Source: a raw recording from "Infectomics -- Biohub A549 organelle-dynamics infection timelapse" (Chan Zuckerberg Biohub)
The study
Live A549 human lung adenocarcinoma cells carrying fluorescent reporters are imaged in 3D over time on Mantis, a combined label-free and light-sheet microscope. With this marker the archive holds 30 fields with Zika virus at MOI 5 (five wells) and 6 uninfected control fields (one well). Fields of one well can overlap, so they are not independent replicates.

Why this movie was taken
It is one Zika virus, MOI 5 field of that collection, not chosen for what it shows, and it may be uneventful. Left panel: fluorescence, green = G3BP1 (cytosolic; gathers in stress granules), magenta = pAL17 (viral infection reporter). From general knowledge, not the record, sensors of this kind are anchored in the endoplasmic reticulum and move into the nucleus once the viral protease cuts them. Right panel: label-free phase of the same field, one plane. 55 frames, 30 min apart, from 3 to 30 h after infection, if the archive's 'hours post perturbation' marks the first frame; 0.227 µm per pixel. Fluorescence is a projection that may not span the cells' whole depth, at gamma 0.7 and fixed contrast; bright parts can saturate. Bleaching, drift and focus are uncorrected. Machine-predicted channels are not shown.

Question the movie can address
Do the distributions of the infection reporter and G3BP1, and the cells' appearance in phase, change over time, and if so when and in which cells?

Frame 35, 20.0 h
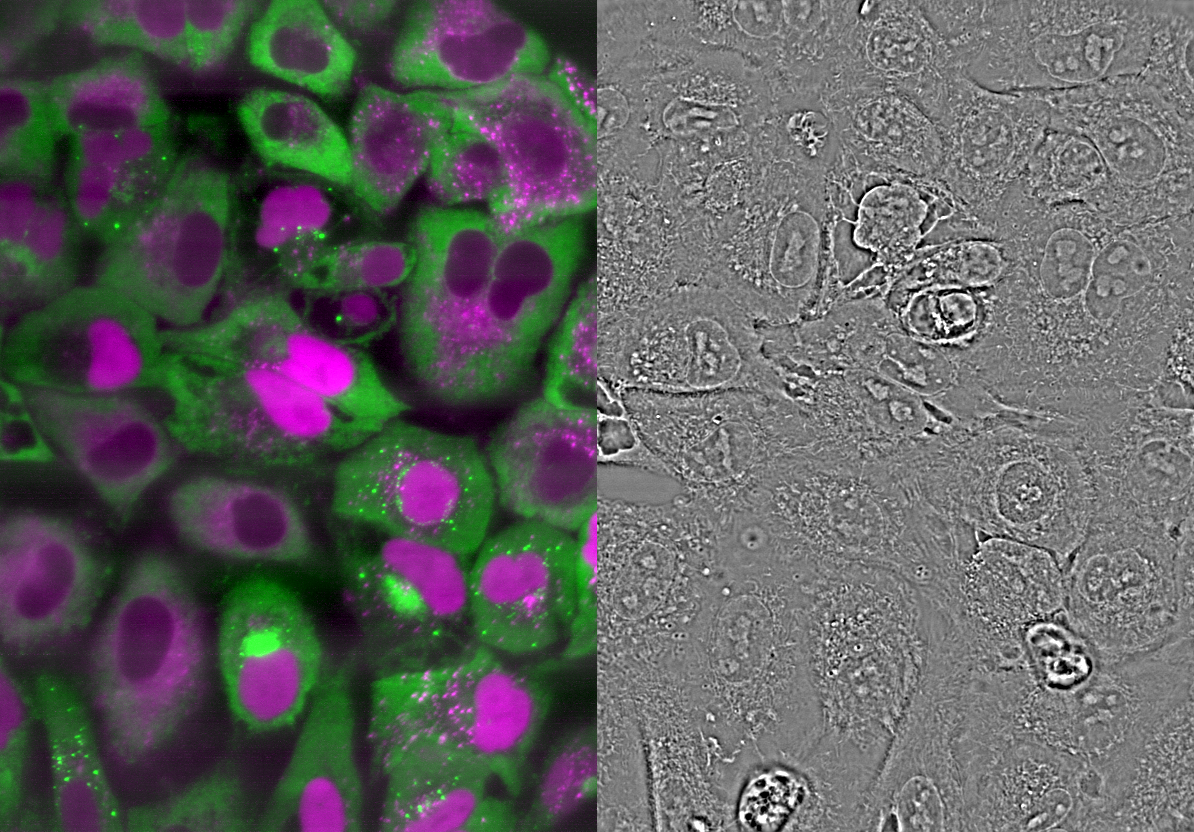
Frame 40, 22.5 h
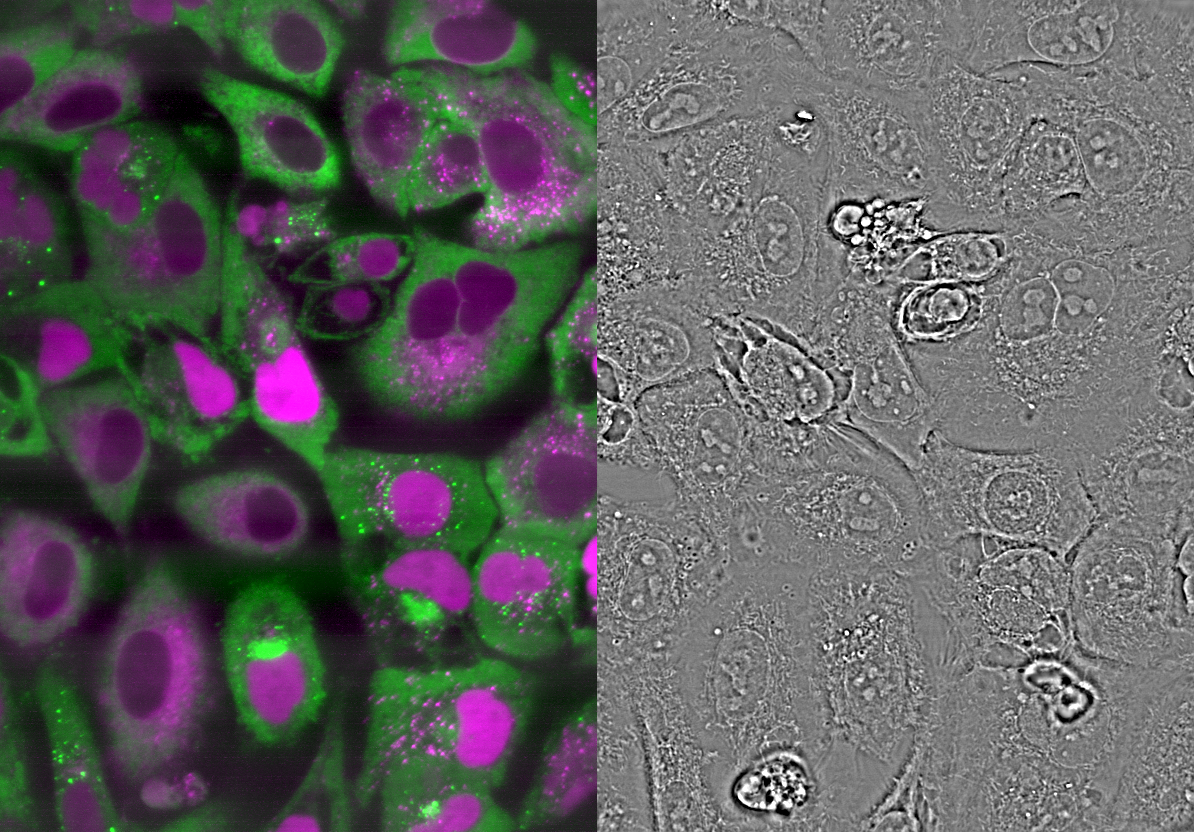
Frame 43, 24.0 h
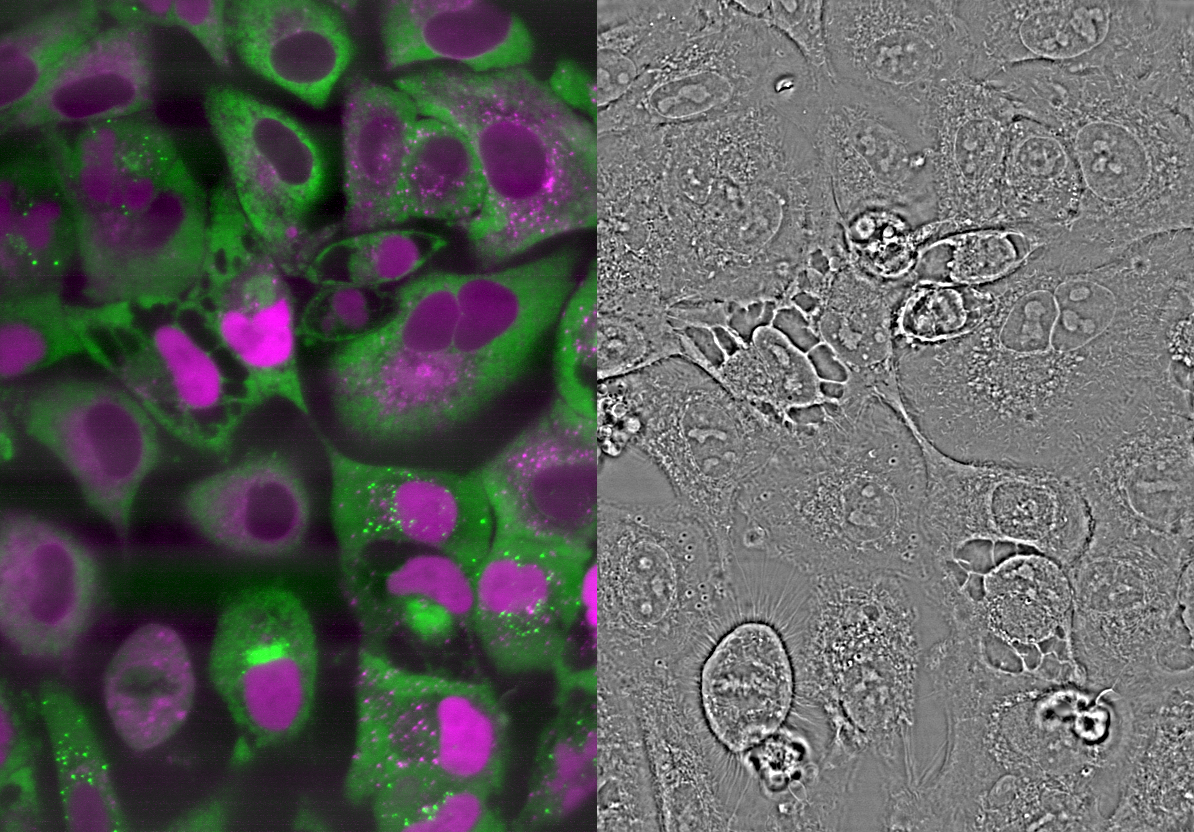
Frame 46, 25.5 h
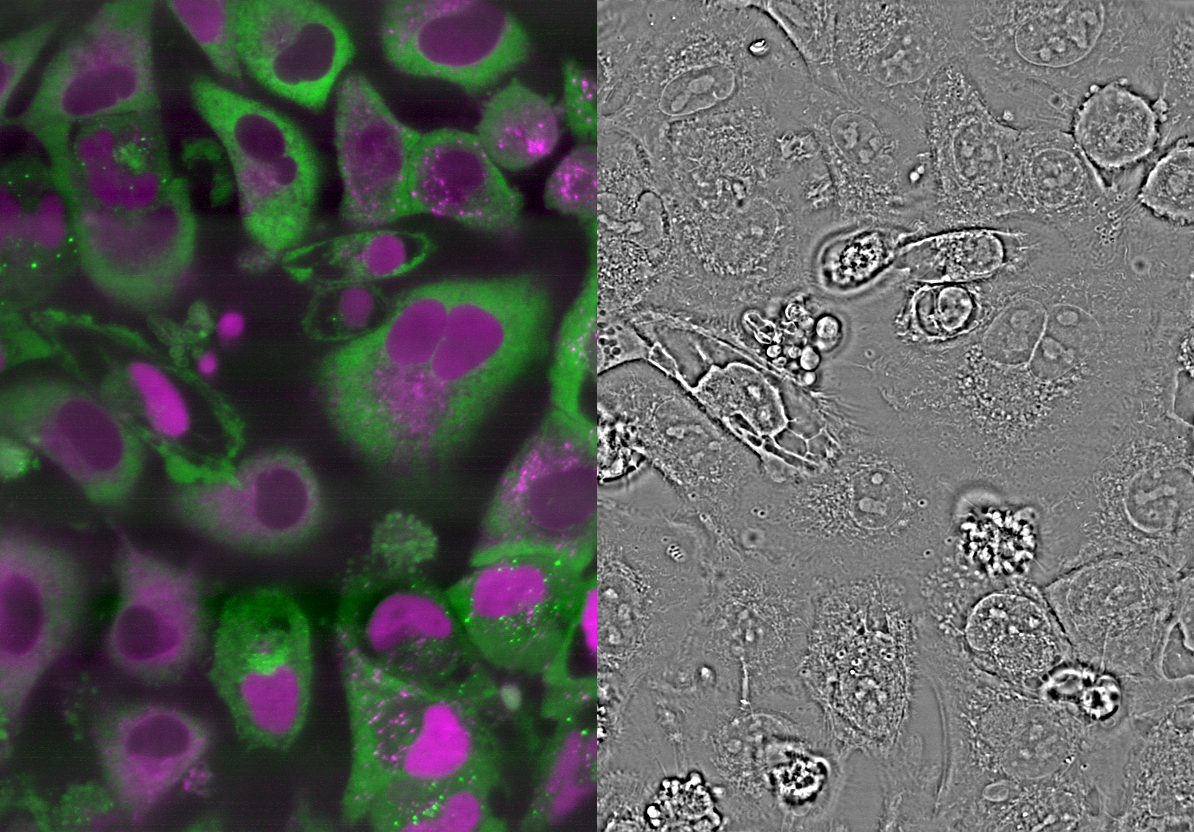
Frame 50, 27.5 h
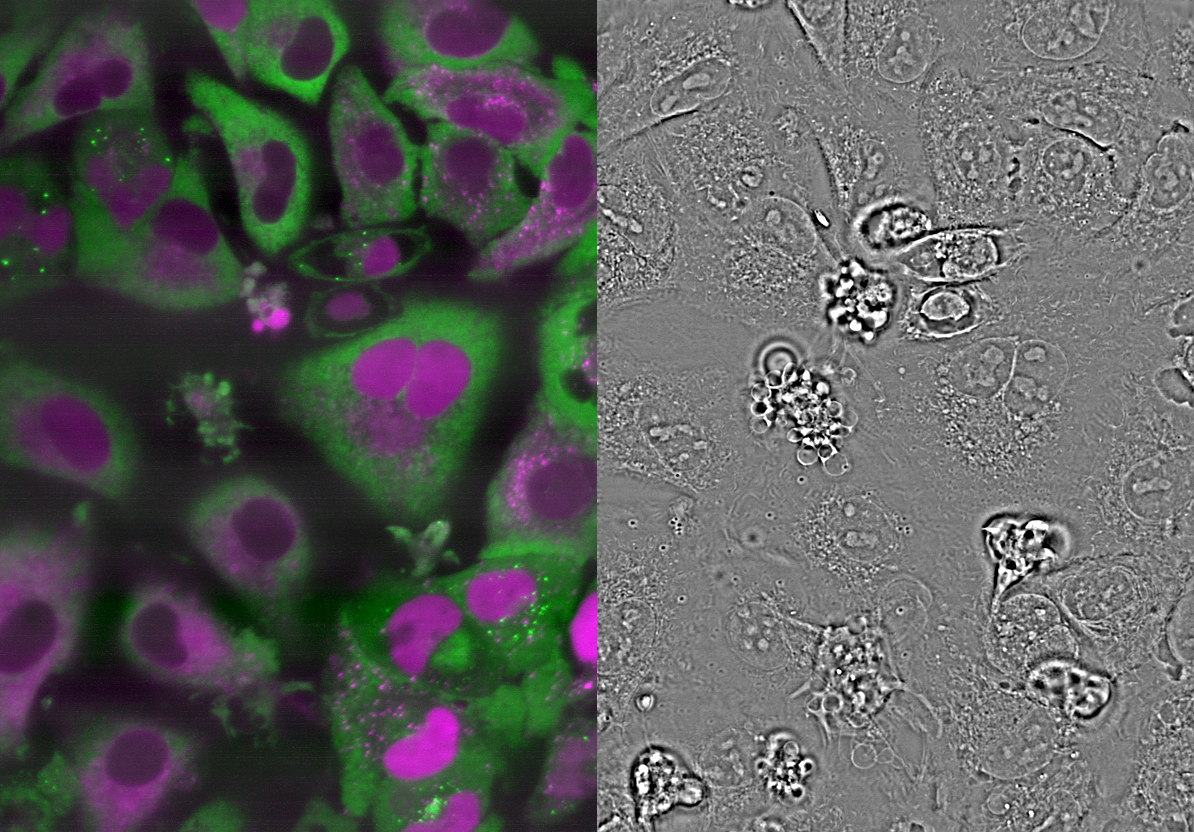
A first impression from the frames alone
A vacuolated, protease-active cell loses its large vacuoles and survives. The frames show small clefts at about 22.5 h becoming large G3BP1-free compartments by 23.5 h. These shrink at 25-25.5 h and are gone by 26-26.5 h, with G3BP1 refilled around an intact pAL17-bright nucleus that is still present at 30 h. From general knowledge, Zika-type vacuolation is usually described as paraptosis-like and leading to death, so regression within about 3 h is unexpected. I infer that the cell resorbed the vacuoles or expelled their contents. The shrinkage follows the death of the directly adjoining cell, so released space or tension could matter, or the spaces were partly intercellular gaps that the cell later covered.

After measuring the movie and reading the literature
Zika-infected cell's large clear spaces disappear within hours
In a dish infected with Zika virus, a cell whose infection sensor had switched on filled with large clear spaces, lost them within about an hour and was still intact when the film ended; four cells in three other infected wells looked similar by eye, but at least two of those died soon afterwards.

What cannot be tested comes first. The film is a projection that may not span the cell's depth, plus one phase plane, with no membrane marker. Whether the clear spaces were closed vacuoles cannot be proved, and projection could make a gap look enclosed.

What is seen: one infection-reporter-positive cell in the lower-right cluster develops clear spaces from 21.5 h and loses them. G3BP1-poor area near the nucleus is 32 µm2 at 21.5 h, 104 at 24 h, 112 at 25 h, 26 at 25.5 h and 4 at 26 h. A hand outline disagrees on size but also reaches zero at 25.5 h. The loss appears in phase too, and the nucleus is followed to 30 h. This confirms the observation in that cell.

Most likely these were largely intracellular compartments (about 65%). An outer G3BP1 rim and inner walls are visible, the last remnant is a crescent round the nucleus, and at 23-24 h the spaces are brighter than nearby medium, 11-18 against mostly about 1 unit. Against this, one space at 25 h is as dark as medium, and the upper space begins along a cell border, so retraction gaps may contribute. Summed G3BP1, the neighbour's brightness and the segmented nuclear area all dip around 24.5-25.5 h, so focus or height probably changed as well. It is unlikely to explain a loss that persists in both channels.

By eye, four cells in three of three other infected movies also lose such spaces; none was seen in two control movies from one well. The automatic measure did not reproduce the loss in the three repeats tested, and one repeat has only a dim reporter. Of five cells in all, two persist to the film's end (one with a shrinking nucleus), two die and one is uncertain. Others kept their spaces until death. Regression is not rescue, and its frequency was not counted.

Cause, organelle and route of emptying are untested. A neighbour's death was not needed in B5 and D5; here its role is open. The G3BP1 body dims with the loss in two cells but not a third, so no link is claimed.

The record has no paper. The nearest opened work is a review of Zika vacuolation leading to paraptosis-like death and a study of transient BK polyomavirus vacuoles. What may be new is reversal in a Zika-infected cell; the primary Zika study was not opened, so this is held at 0.25.

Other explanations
1. Intercellular clefts bridged by retraction fibres, closed by respreading: about 25% as main cause, more likely as a contributor. For: the first upper gap (f34-38) follows the cell border and struts reach the edge in phase; one space is as dark as medium at f45. Against: outer G3BP1 rim, signal above medium at f41-43, perinuclear crescent at f46. Test needed, 3D stack or membrane/dextran marker: not available.
2. Neighbour slid over a still vacuolated cell: about 5%. Against: border with the right neighbour stays visible f46-50, nucleus and phase outline continue. Summed G3BP1 does rise from 294 (f46) to 410 (f48), which this rival would also give, but it stays below the starting 510.
3. Focus, height or projection effect alone: about 5%. Something shifted at f44-46, but the structures go in both channels and stay gone.
4. Death of the neighbour as the trigger: untested here; in B5 and D5 regression occurs with no abutting death seen, so it is not needed in those two cells.

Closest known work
- PMC6971992 (passages opened), nearest for this virus: review summarising Monel et al. 2017, where time-lapse and electron microscopy showed ER-derived vacuoles in Zika-infected cells ending in paraptosis-like death. Same virus and kind of vacuolation; passages read do not mention regression. Monel itself (PMC5470047, from the reference list) was not opened and may show reversals.
- PMC11581322 (passages opened), nearest for reversal: BK polyomavirus causes vacuoles at 6-24 h that mostly vanish by 36-48 h in time-lapse, of endo-lysosomal origin. Same: virus-linked vacuoles reverse in living cells. Differs: non-enveloped DNA virus, very high dose, massive uptake.
- PMC7508361 (passages opened): Zika vacuolation in human myoblasts, fixed at 48 h; no reversal in passages read.
- PMC5342458 (not opened; title and opening only): review of vacuolization in cell death and survival.
- PMC9655878 (not opened; abstract opening only): osmotically reversible MxA condensates in A549 cells.
Left as possibly new: loss of the spaces in a single Zika-infected, protease-active cell followed for hours.

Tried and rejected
Automated ring measure in other wells: did not reproduce the visual loss in any of the three cells tested, because rings include medium or neighbours. Point intensities in those wells: mostly missed the spaces. Absolute clear area: methods differ; only timing is used. Survival as a general outcome: rejected, 2 of 5 died. Neighbour death as a general trigger: not needed in B5 and D5. Osmotic link to the G3BP1 body: dropped as a claim. Overlap or fusion with the right neighbour: border remains visible. Not done: counting all vacuolated cells and fates, 3D enclosure, survival past 30 h, reading Monel 2017.

